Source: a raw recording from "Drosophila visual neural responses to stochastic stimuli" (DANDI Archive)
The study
The authors image neurons of the motion-detection circuit in the optic lobe of living Drosophila melanogaster viewing visual stimuli. They alter ion channel expression in single cell types to ask how the timing of inputs to the direction-selective T4 and T5 cells relates to the speed tuning of motion detection.

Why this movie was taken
It is one of many recordings and was not chosen for what it shows. This is a female control fly with no manipulation listed; other flies in the set have RNAi against slowpoke or cacophony in Tm3. Axons of Tm3 neurons, excitatory medulla inputs to T4, carry GCaMP6f (brighter when calcium rises). One grey fluorescence panel; excitation 930 nm. The clip is a 59.69 s excerpt (raw frames 3917-4696 of 11369), 4 raw frames averaged per movie frame, about 0.31 s apart, assuming the stated 13 Hz rate (the series header says 3 Hz, taken to be an error). Stimulus identity and timing in the clip, and the scale, are not stored. Frames appear already motion-corrected, so black margins and jumps can occur; 50 strongly shifted raw frames were moved back. Smoothing is 1 px, contrast is fixed, and the view may be rotated or mirrored. Horizontal stripes or uniform flicker are probably stray stimulus light.

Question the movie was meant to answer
Does calcium fluorescence in control Tm3 axons change over time during a visual stimulus session, and if so where and how fast?

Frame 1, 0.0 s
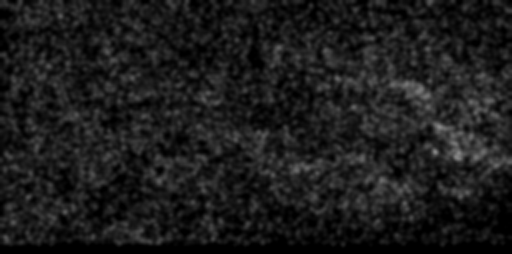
Tm3 neurons carry the ON, or brightness-increment, signal of the fly's motion pathway. In other work, each Tm3 receives input from the lamina cell L1, depolarises when its point in visual space brightens, and excites T4 dendrites in medulla layer M10 through cholinergic terminals; its axon also continues to the lobula. T4 compares this input with differently timed signals from neighbouring columns, so the kinetics of Tm3 help set which speeds T4 prefers. Depolarised terminals open voltage-gated calcium channels such as cacophony, and calcium-activated potassium channels such as slowpoke help repolarise them. This control fly should have both at normal levels. GCaMP6f reports the resulting axonal calcium, somewhat slower than the voltage itself.

At this moment most of the labelled axons seem to hold little calcium, with fluorescence barely above photon noise. The clearest signal comes from a few patches lined up in an oblique, broken band, with a fainter band running alongside, probably axon terminals grouped by layer, though which layers I cannot tell. One frame cannot separate active terminals from those that simply contain more indicator or lie better in focus. With stimulus timing unknown, this serves as a reference: columns receiving a brightness increment should brighten briefly and then decay.

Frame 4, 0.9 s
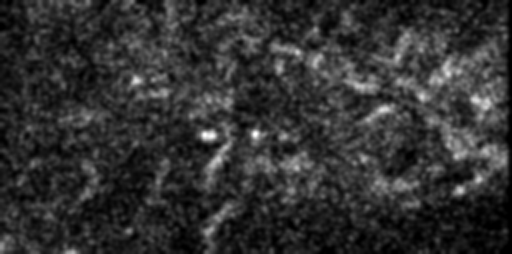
Many Tm3 axons brighten together within one frame step of about 0.3 s, after little change over the first 0.6 s. A calcium rise could do this: if a brightness increment reached many columns at once, their terminals would depolarise, voltage-gated channels would admit calcium, and GCaMP6f is fast enough to report it in that time. Supporting this, the long branch along the oblique band, a pair of puncta and patches beside the band were already faintly traceable at 0.3 to 0.6 s, and brighten in place.

Focus is a weaker alternative. The first frame is soft, but fine structure along the band has recovered by 0.3 s while its brightness stays low, so regained focus alone did not produce the surge two steps later. The brain has also almost stopped shifting sideways by 0.9 s. The thin oblique processes, probably axon stretches, do stand out much more than before, so a small move in depth, which registration cannot undo, may add to the gain. Decay of the patches while the same processes stay recognisable would favour calcium; a different set of processes would favour movement.

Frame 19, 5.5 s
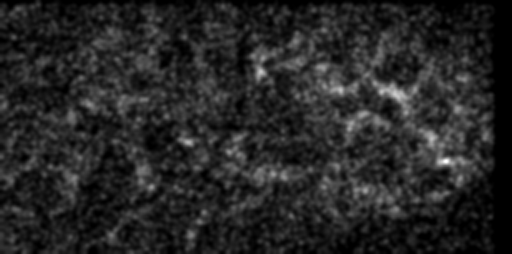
The Tm3 axons do not hold the brightening of 0.9 s: they fade in steps to near baseline by 2.5 s, then surge twice more, at 2.8 to 3.1 s and at 4.3 to 4.6 s, with a partial fall by 4.0 s between. GCaMP6f could follow calcium pulses about 1.5 to 2 s apart, with channels closing and calcium being pumped out or buffered each time the terminals repolarise. Repeated brightness increments within one stimulus could drive this, though that is a guess.

The surges do not recruit the axons equally. The straight processes and paired puncta conspicuous at 0.9 s are weaker at 3.1 s, when a beaded, branching process along the oblique band stands out, yet both groups are bright together at 4.3 s. The brain is almost still sideways over these three peaks, so unequal drive is a fair explanation, although a small depth change could also favour some neurites. From 4.6 s the brain drifts steadily, the band smears at 4.9 s, and it is displaced at 5.5 s, so differences in those last frames are not safe evidence of calcium.

The continuous process at 3.1 s suggests that part of the band is one axon or branch with varicosities rather than a row of separate terminals.

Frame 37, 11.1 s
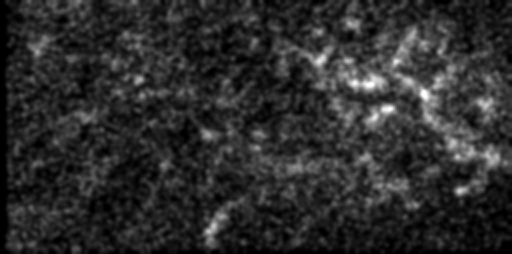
The Tm3 axons flare once more at 5.8 s, mainly in the central patch, lose fluorescence along the oblique band by about 6.5 s, stay dim for some four seconds, then brighten abruptly in one step between 10.8 and 11.1 s. Renewed calcium entry is now the stronger explanation: parts of the same forked process remain traceable while dim, notably at 9.2 s, and that process then brightens along its length. A brightness increment in its part of visual space could have depolarised it, though without stimulus timing that is a guess.

The rise is selective. Patches beside the fork and a short process at the far edge of the arbor field brighten strongly, while the fainter parallel band and a curved process near the band's end change little, which argues against stray light or a uniform gain in signal. It would fit columns driven unequally, but a tilt or depth shift could also favour some neurites. The tissue drifts slightly at the onset, and fine branches sharpen as they brighten, so part of the increase may be better focus.

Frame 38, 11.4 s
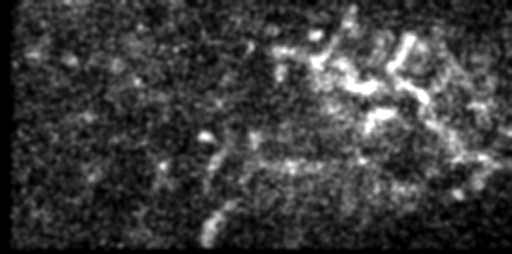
The Tm3 axons are still in the rising phase of the surge. Within one step of about 0.3 s, the branches and patches along the upper part of the oblique band brighten strongly, mostly in place. Continued calcium entry during sustained or repeated depolarisation would do this, and GCaMP6f's own rise time could stretch a brief entry over both frames. The shapes at 11.1 s remain recognisable, which supports calcium more than the changing neurites at 0.9 and 3.1 s did.

Focus still matters. Neighbouring spots merge into continuous curved processes with crisp edges, and a thin process and compact puncta away from the band emerge or sharpen together. The band's far end thins without a comparable gain, so either its columns are driven less or the tissue has tilted. Dark gaps between axons persist, arguing against stray light. Probably calcium and improved focus add together; a decay with these outlines still sharp would separate them.

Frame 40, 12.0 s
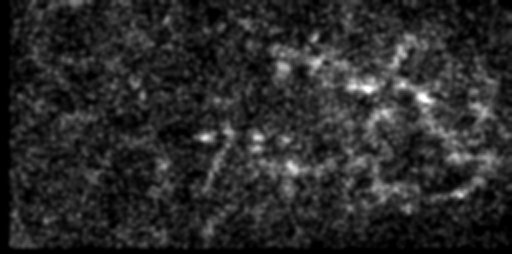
The Tm3 axons end this surge abruptly: the branches along the oblique band stay bright until 11.7 s, then lose much of their fluorescence within one step of about 0.3 s. The main fork, the patch beside it and the curved process below it fade largely in place, still recognisable, as expected if the terminals repolarised, calcium channels closed and calcium was cleared. The labelled upper region as a whole loses about 60% of its signal above the quiet level. That is fast but possible for GCaMP6f, whose half-decay was about 0.3 s in hippocampal dendrites (PMC5138832). This largely meets the test I set for a calcium decay.

Movement may still contribute. The brain holds the same sideways position through the fall, so any movement would have to be in depth. A curved process near the band's far end becomes more continuous while a thin oblique process away from the band narrows. Timing also differs: the short process at the arbor's edge is already fading at 11.7 s, when that oblique process and a nearby punctum are brighter than before. Columns driven at different times could do this, but so could a tilting plane.

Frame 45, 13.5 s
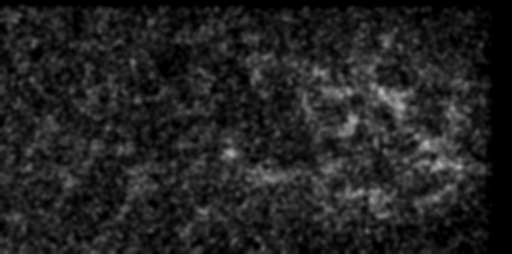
The Tm3 axons flare once more and then dim, and calcium and movement are hard to separate here. At 12.6 s the fork and the beaded branch running from it become bright and continuous, and the diffuse fluorescence around them rises too, as it would if many neighbouring axons admitted calcium together. By 12.9 s the same branch is dim and broadened into soft patches, as expected if it left the focal plane or moved while raw frames were being averaged; a calcium fall alone should dim an axon without widening it.

At 13.2 s the fork's bead and the short side branch further along look much as they did at 12.0 s, so the plane may be rocking slightly. The thin oblique process away from the band is weak as the fork peaks, which fits a tilting plane or unequal drive. By 13.5 s the brain has drifted well to one side and nearly everything is faint; the sudden jump in view partly reflects how the frames were realigned.

The region as a whole dims from 12.6 to 13.5 s, which suggests that calcium fell as well, but the drift makes the timing unreliable.

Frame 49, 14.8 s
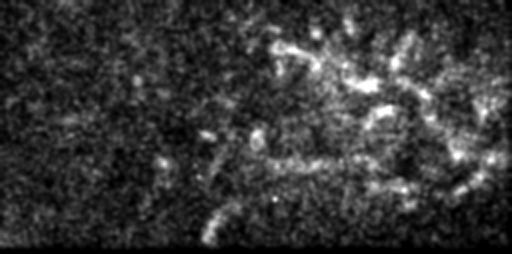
The Tm3 axons brighten twice here, first locally, then across most of the labelled arbor. At 13.8 s the fork's branches, the hooked process below them and part of the parallel band brighten, then soften and fade through 14.2 s. At 14.5 s nearly all outlines disappear, but the region's total fluorescence hardly changes, so the axons are smeared by the moving brain rather than dimmed. By 14.8 s many of the same processes return, sharper and brighter, joined by the curved process and isolated puncta away from the band.

The return of the outlines is mostly the brain coming back to its place, but the added brightness is probably calcium: the upper band as a whole gains more than half in one step of about 0.3 s, more than sharper focus alone should give. Unlike the selective rise at 11.1 s, this one includes the previously weak parallel band, so a brightness increment driving many columns together could explain it. Dark gaps between axons again argue against stray light alone. A gradual fade with these outlines still sharp would support calcium.

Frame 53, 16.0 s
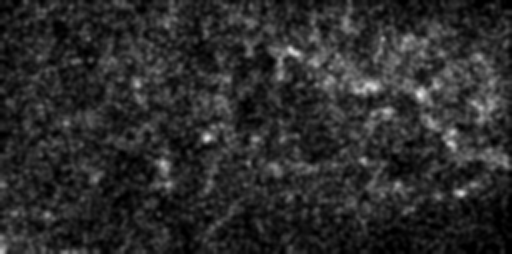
The Tm3 axons along the oblique band peak at 15.1 s and then fade over about 0.9 s, in the clearest calcium-like decay so far. The fork, the central patch and the bead between them brighten further, then lose fluorescence in steps while staying recognisable in place; at 15.7 s the branch beyond the patch is dimmer but still a thin, traceable line. Terminals that repolarise, close their calcium channels and clear calcium would do this, at a pace GCaMP6f can follow. It largely meets the test I set at 14.8 s, and suggests calcium contributed to that rise.

Movement still adds to it. The hooked process and the curved process near the field's edge dim while the band is still rising, and the curved process partly recovers before thinning to a trace. Of two neighbouring puncta, both weaken at 15.7 s but only one returns by 16.0 s. Columns driven at different times could explain some of this, but a rocking plane is likelier. The last, general dimming, with outlines fragmenting, may be partly defocus.

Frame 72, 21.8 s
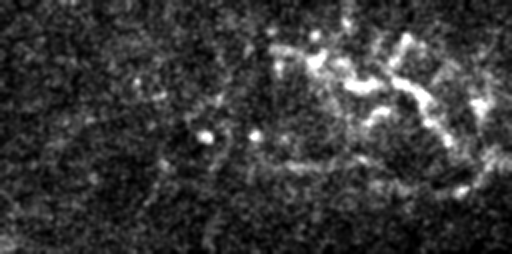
The Tm3 axons stay near baseline for about four to five seconds, then produce a surge about as strong as the one at 11.4 s, beginning after 20.9 s and high by 21.8 s. Calcium entry is now the best explanation for much of it. At 20.0 s the central patch, the long branch beyond it and the hooked process below are faint but traceable, in nearly the same outlines that are intensely bright at 21.8 s, and the brain is almost still sideways throughout, so these neurites had not simply left the plane. A brightness increment reaching their columns could have opened their calcium channels, though that remains a guess.

The rise is again selective: the oblique band, its side branch and two isolated puncta gain most, while the parallel band and the curved process near the band's end gain much less. Some change in depth may still contribute, since the balance of bright neurites differed at 20.9 s. The long dim phase after a similar one before 10.2 s hints at repeated stimulation, but two pauses cannot establish a rhythm.

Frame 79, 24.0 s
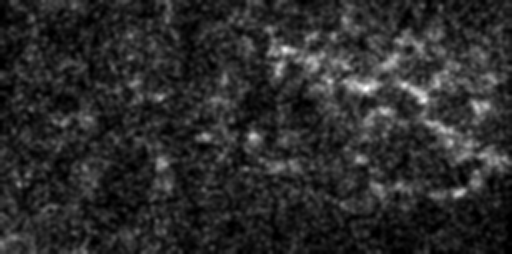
The Tm3 axons now lose about half of the calcium-like surge, in the best-supported decay so far, better than the one ending at 16.0 s. The long branch, side branch and central patch lose much of their fluorescence over about 1 s, to 22.8 s, partly recover at 23.1 s, and remain traceable in the same places through 24.0 s, with the brain almost still. Focus loss alone should have blurred or replaced them; falling calcium after partial repolarisation, as channels close and pumps and buffers remove the ion, explains a fade in place. It also strengthens the case for calcium entry at 21.8 s. At 24.0 s the band is still nearly twice its quiet brightness, so calcium has not returned to rest and some drive probably continues.

The axons do not fade in step. The hooked process drops first, by 22.2 s, and the long branch by 22.5 s, while the central patch and two isolated puncta stay bright longer; the puncta fade mainly between 23.1 and 23.4 s. Columns driven at different times or unequal clearance could cause this, but so could slight tilting.

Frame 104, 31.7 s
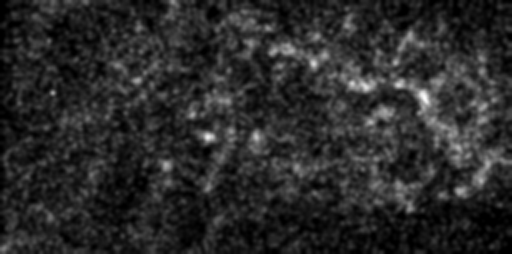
The Tm3 axons rebound, go through another quiet phase and then brighten again, which strengthens the case for repeated visual drive. Fluorescence climbs to a second peak at 24.9 s, in the same branches, patch and puncta as at 21.8 s, and the band is still bright at 25.2 s, so the decay I described in the last note was not the end of the active phase. By 26.5 s the terminals have dimmed broadly, and they stay low through 31.1 s, as expected if depolarisation had stopped and calcium was cleared. The bend is faint but traceable at 30.5 s. At 31.4 s the central patch, hooked process and side branch brighten in one step, and at 31.7 s the bend is bright in nearly the same place, favouring renewed calcium entry.

Surges have now begun near 0.9, 11, 21 and 31 s, about 10 s apart. A stimulus alternating with a blank would probably do this. Fly movements locked to the stimulus could too, but the onsets at 21.5 and 31.4 s come with almost no sideways displacement. The curved lower process seen at 25.2 s recovers little at 31.7 s, so either its drive or its depth differs.

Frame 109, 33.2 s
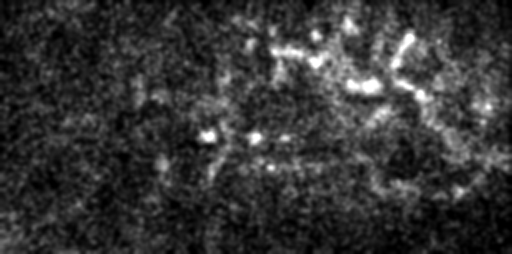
The Tm3 axons, already active since 31.4 s, reach their strongest rise of this phase only now, in one step of about 0.3 s after 32.9 s. Calcium entry probably drives much of it, and a brightness increment reaching many columns could be the trigger. Before that, the axons dim at 32.0 s and partly recover at 32.3 to 32.6 s, mainly around the bend, while the side branch and isolated puncta are weak or missing. Such opposite changes fit a plane rocking between two depths, and the brain also shifts slightly sideways at 32.0 s.

At 32.9 s the side branch and puncta reappear faintly, roughly as at 31.7 s, so the plane had probably returned already. The much brighter signal at 33.2 s, in the central patch, long branch, side branch and puncta, is then hard to explain by depth alone, although sharper outlines show that focus may have helped. The bend's continuation and the lower curved process gain less or little, so the drive or focus is uneven.

The strongest rise thus comes about 2 s after the phase began, so calcium within one phase varies much more than a single step of depolarisation would predict.

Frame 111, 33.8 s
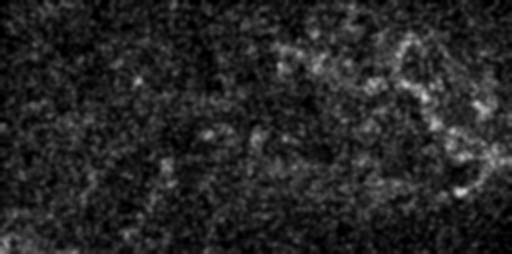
The Tm3 axons hold this surge for barely one frame step, then lose most of it within about 0.6 s, faster than the decay after 21.8 s. The side branch and isolated puncta drop sharply by 33.5 s, the central patch begins to fall, and the long branch stays bright until 33.5 s before fading by 33.8 s. The upper band loses about three quarters of its signal above the quiet level. Repolarisation and calcium clearance could dim the axons in place like this, at a pace near the limit of GCaMP6f.

The axons do not all fall together. As the side branch dims, the bend's continuation holds its brightness and looks more continuous at 33.5 s, and the tip of the lower curved process is still bright at 33.8 s. The side branch, a thick rod at 33.2 s, now looks like a thin hook, possibly a different optical section through it. A tilting or sinking plane could explain this, but so could columns whose drive ends at different times, since the brain barely moves sideways here. The movie does not decide between them.

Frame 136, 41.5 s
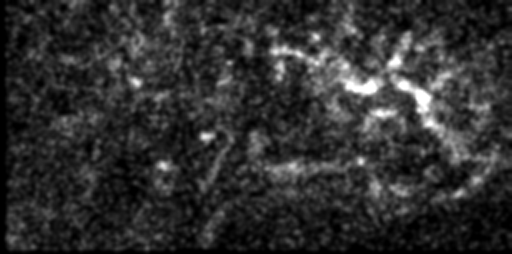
The Tm3 axons start another strong surge between 40.9 and 41.5 s, after a quiet phase that holds from 36.3 s. Calcium entry probably drives much of it: the long branch is faint but traceable at 39.1 and 40.3 s, then intensely bright along nearly the same path. The central patch, side branch and isolated puncta brighten too, and the parallel band more modestly. The lower curved process, visible throughout the quiet phase, gains little, so a uniform gain in signal is unlikely; it may just hold more resting indicator or lie in better focus.

The drop I described at 33.8 s did not end the active phase, because several axons brighten again at 35.1 s, though the brain has drifted sideways. Active phases now recur about every 10 s, each lasting roughly 5 s, which suggests alternating stimulus and blank. Large drifts fall mostly within active phases, so stimulus-locked fly movement could add to the rhythm. However, they come well after the onsets, as at 34.2 to 35.4 s, and the onsets themselves show little sideways movement, so drift is unlikely to be what starts each phase. Sharper outlines at 41.5 s suggest focus helped.

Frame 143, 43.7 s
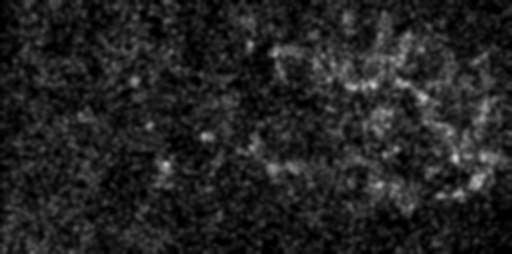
The Tm3 axons stay active for about 2 s, but their calcium signal is uneven. After the 41.5 s peak, the long branch, central patch and side branch drop within one step of about 0.3 s yet remain traceable in place, consistent with partial calcium clearance. They then recover out of step: the long branch brightens at 42.5 s while the side branch is weak, whereas at 43.1 s the side branch and central patch are bright and the long branch has faded. Columns driven at different moments, as a moving or fluctuating stimulus might do, could produce this, but so could a tilting plane.

By 43.7 s all three are dim but keep their positions, while the lower curved process stays bright, so signal was not lost uniformly. Calcium is probably falling in the driven terminals, although the hooked process has become a diffuse patch, a sign of some depth change. Earlier falls like this were followed by rebounds, so the active phase may not be over.

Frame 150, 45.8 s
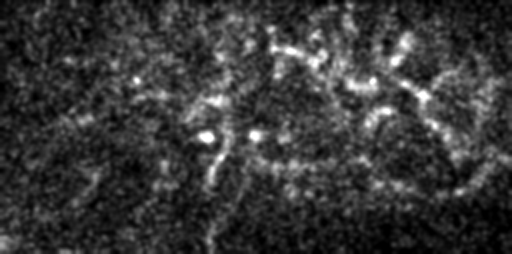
The Tm3 axons were still in their active phase. A modest rise at 44.9 s, in the long branch, central patch, side branch and one isolated punctum, is largely lost by 45.2 s. By 45.8 s much of the labelled arbor brightens strongly, within one step of about 0.3 s, including axons far from the band that gain little in most surges. Renewed depolarisation of many columns could admit calcium this fast, and the timing, over 4 s after onset, fits the length of earlier active phases.

Depth movement may contribute, but it is not required. The hooked process, a diffuse patch at 43.7 s, returns as a crisp arch, and a long thin process passing between the two brightest puncta emerges from only faint traces. That process, probably an axon stretch, has brightened at the same place in several earlier surges, so it could simply have gained calcium again, and the brain does not move sideways. The lower curved process becomes thinner and gains no brightness, arguing against stray light or a uniform gain. A fade in place with these outlines still sharp would favour calcium.

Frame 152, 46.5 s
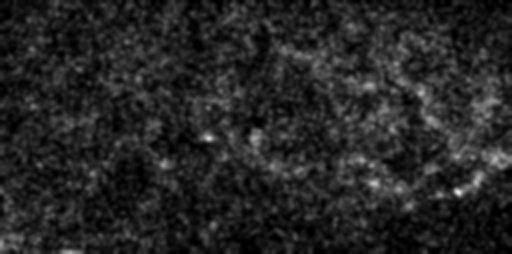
The Tm3 axons lose most of the 45.8 s surge in two steps, over about 0.6 s. Falling calcium probably explains part of this: if the terminals repolarised, calcium channels would close and pumps and buffers would clear the ion. The long branch, central patch and two brightest puncta dim at nearly the same positions, and the diffuse fluorescence around them falls too. That haze probably comes from many out-of-focus axons, so a small depth shift should affect it less than it affects a thin process.

The test I set is only partly met, because outlines do not stay sharp. The long thin process between the puncta breaks into fragments and then almost disappears, the hooked process softens and is lost, and one punctum broadens as it dims. The lower curved process instead holds or gains brightness, as a tilting plane could produce. Calcium clearance and defocus probably combine, making the decay look faster than the calcium fall itself. Earlier rebounds mean the active phase may not be over.

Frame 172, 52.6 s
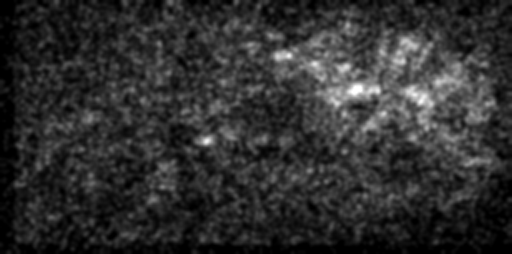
The Tm3 axons go quiet and then start another active phase, the sixth at roughly 10 s spacing, which further supports repeated visual drive. The 45.8 s surge does not rebound: terminals are broadly dim by 47.4 s and stay low through 50.5 s, as expected if depolarisation had stopped and calcium was cleared. At 51.7 s the central patch and the long branch beyond it are modestly brighter and traceable, and by 52.6 s both are much brighter at nearly the same positions. One isolated punctum and the diffuse fluorescence around the upper band rise too, so renewed calcium entry across many columns is likely.

Movement is also strong here. The brain has shifted sideways, and the lower curved process, visible throughout the quiet phase, is lost as the band peaks, so the plane has probably tilted or changed depth. The bright patches are broader than the outlines at 51.7 s, so sharper focus alone explains this rise poorly, but movement locked to the stimulus remains possible.

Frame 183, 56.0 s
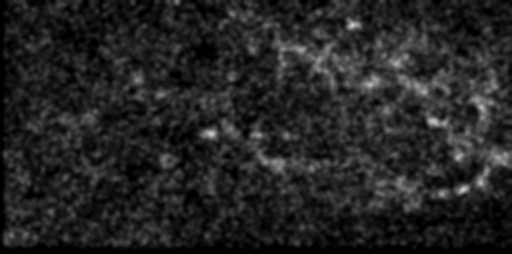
The Tm3 axons remain active for about 3 s more, then fall back near baseline, so this phase again lasts roughly 4 to 5 s. The central patch, long branch and side branch are intense at 53.8 s, dim sharply by 54.2 s, and return in nearly the same outlines by 54.8 s. The cause of that dip is unclear. The diffuse fluorescence of the whole region falls with the branches, without sideways movement, and the loss of about half the signal in 0.3 s is no faster than the fall at 12.0 s, so a brief lapse in drive with calcium clearance is possible. However, one punctum outside the band stays bright as its neighbours vanish, which also fits a depth excursion.

By 55.4 s the side branch has weakened while the long branch is stronger, so either their columns are driven unequally or the plane is tilting. By 56.0 s the band is faint, as expected if terminals repolarised and cleared calcium. The lower curved process stays bright and beaded, though, and the long branch is reduced to a short remnant, so a depth change may have steepened the fall and a rebound cannot be excluded.

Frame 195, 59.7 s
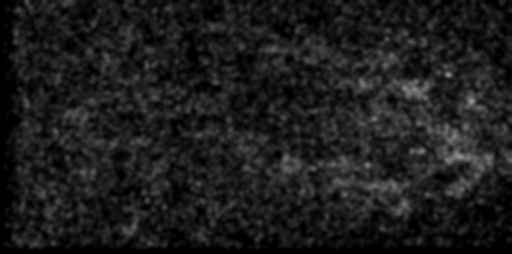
The Tm3 axons settle into another quiet phase, and the rebound I left open at 56.0 s does not appear: the upper band stays faint through 59.7 s, as expected if depolarisation had stopped and calcium was cleared. The lower curved process and a spot near the band's end are the exception. They stay bright or brighten until 57.2 s and then fade over about 2 s, while the band barely changes. Late calcium clearance in a few terminals could explain this, but their outlines soften, the spot changes shape, and the brain has drifted sideways by 59.1 s, so a depth change is at least as likely.

The clip ends before the next active phase would be due, near 61 s, so the rhythm gets no further test. Overall, Tm3 fluorescence changes most along the upper part of the oblique band, rising within about 0.3 to 1 s and falling by half or more in roughly 0.3 to 2 s, while the lower curved process hardly changes. The same axons are recognisable in quiet and active phases, so calcium probably drives the rhythm, but movement leaves the kinetics of single surges uncertain.

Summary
Tm3 neurons relay brightness increments to T4. In other work, visual drive depolarises their terminals, opens voltage-gated calcium channels and raises GCaMP6f fluorescence; repolarisation and calcium clearance then lower it. Here the labelled axons alternated between active phases of about 5 s and quiet phases of about 5 s. Active phases began near 0.9, 11.1, 21.5, 31.4, 41.2 and 51.7 s, a regular spacing of about 10 s. Within them, fluorescence rose and fell repeatedly, often every 1 to 2 s, strongest along the oblique band. The same axons can be recognised in quiet and active phases, and at least three onsets came with almost no sideways brain movement, so calcium probably drives most of the rhythm. The best-supported changes were the rises at 21.8 and 41.5 s, and the fade in place from 21.8 to 24.0 s, which removed only about half of the surge before a second peak at 24.9 s. Other details, such as the smeared outlines at 4.9, 14.5 and 52.6 s, came from brain movement, and some dips, as at 54.2 s, remain ambiguous. The axons ended near baseline at 59.7 s. Repeated visual drive is the likeliest cause of the rhythm, and another control fly shows a weaker rhythm of similar period, but stimulus timing is unknown.

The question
Yes, with limits. Fluorescence in control Tm3 axons clearly changes over time, and calcium is the likeliest cause. Averaged over active phases, the central patch, side branch and upper part of the oblique band are about 2.3 to 2.5 times as bright as in quiet phases, the long branch about 1.7 times, and the parallel band about 1.4 times; the lower curved process does not change. Surges rise within about 0.3 to 1 s, fall by half or more over roughly 0.3 to 2 s and come in phases about every 10 s. Frames at 20.0 to 24.0 s and 40.3 to 41.5 s show this best; 0.0 and 59.7 s show the low state. Depth movement, 0.3 s sampling, peaks that reach the display ceiling and missing stimulus times prevent measurement of true calcium kinetics or proof that the stimulus caused them.

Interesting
First, large brain drifts fall mostly in active phases, but usually well after the onset, and the phase from 41 to 47 s has none. The fly may move in response to the stimulus, so behaviour could modulate Tm3 calcium late in a phase, but it is unlikely to start the phases. Confidence is moderate for the timing, low for its cause. Record walking or leg movement and stimulus times alongside Tm3 GCaMP and a calcium-insensitive red marker; the red signal would expose depth artefacts.

Second, neighbouring processes peak out of step, as when the long branch is bright at 42.5 s but the side branch peaks at 43.1 s. Axons may be driven in sequence by a moving or fluctuating stimulus, but tilt is a serious rival. Tm3 processes in M10 do not match single columns closely (PMC5435463), so neighbours here need not view neighbouring points. Confidence is low. Map each terminal's receptive field using fast volumetric imaging, then test whether delays follow stimulus direction.

Third, the lower curved process stays visible through the quiet phases and gains nothing on average during active ones. It may have higher resting calcium, more indicator, weaker drive or belong to another layer. Confidence is high for the difference, low for its cause. Ratiometric imaging with sparse labelling could separate these.

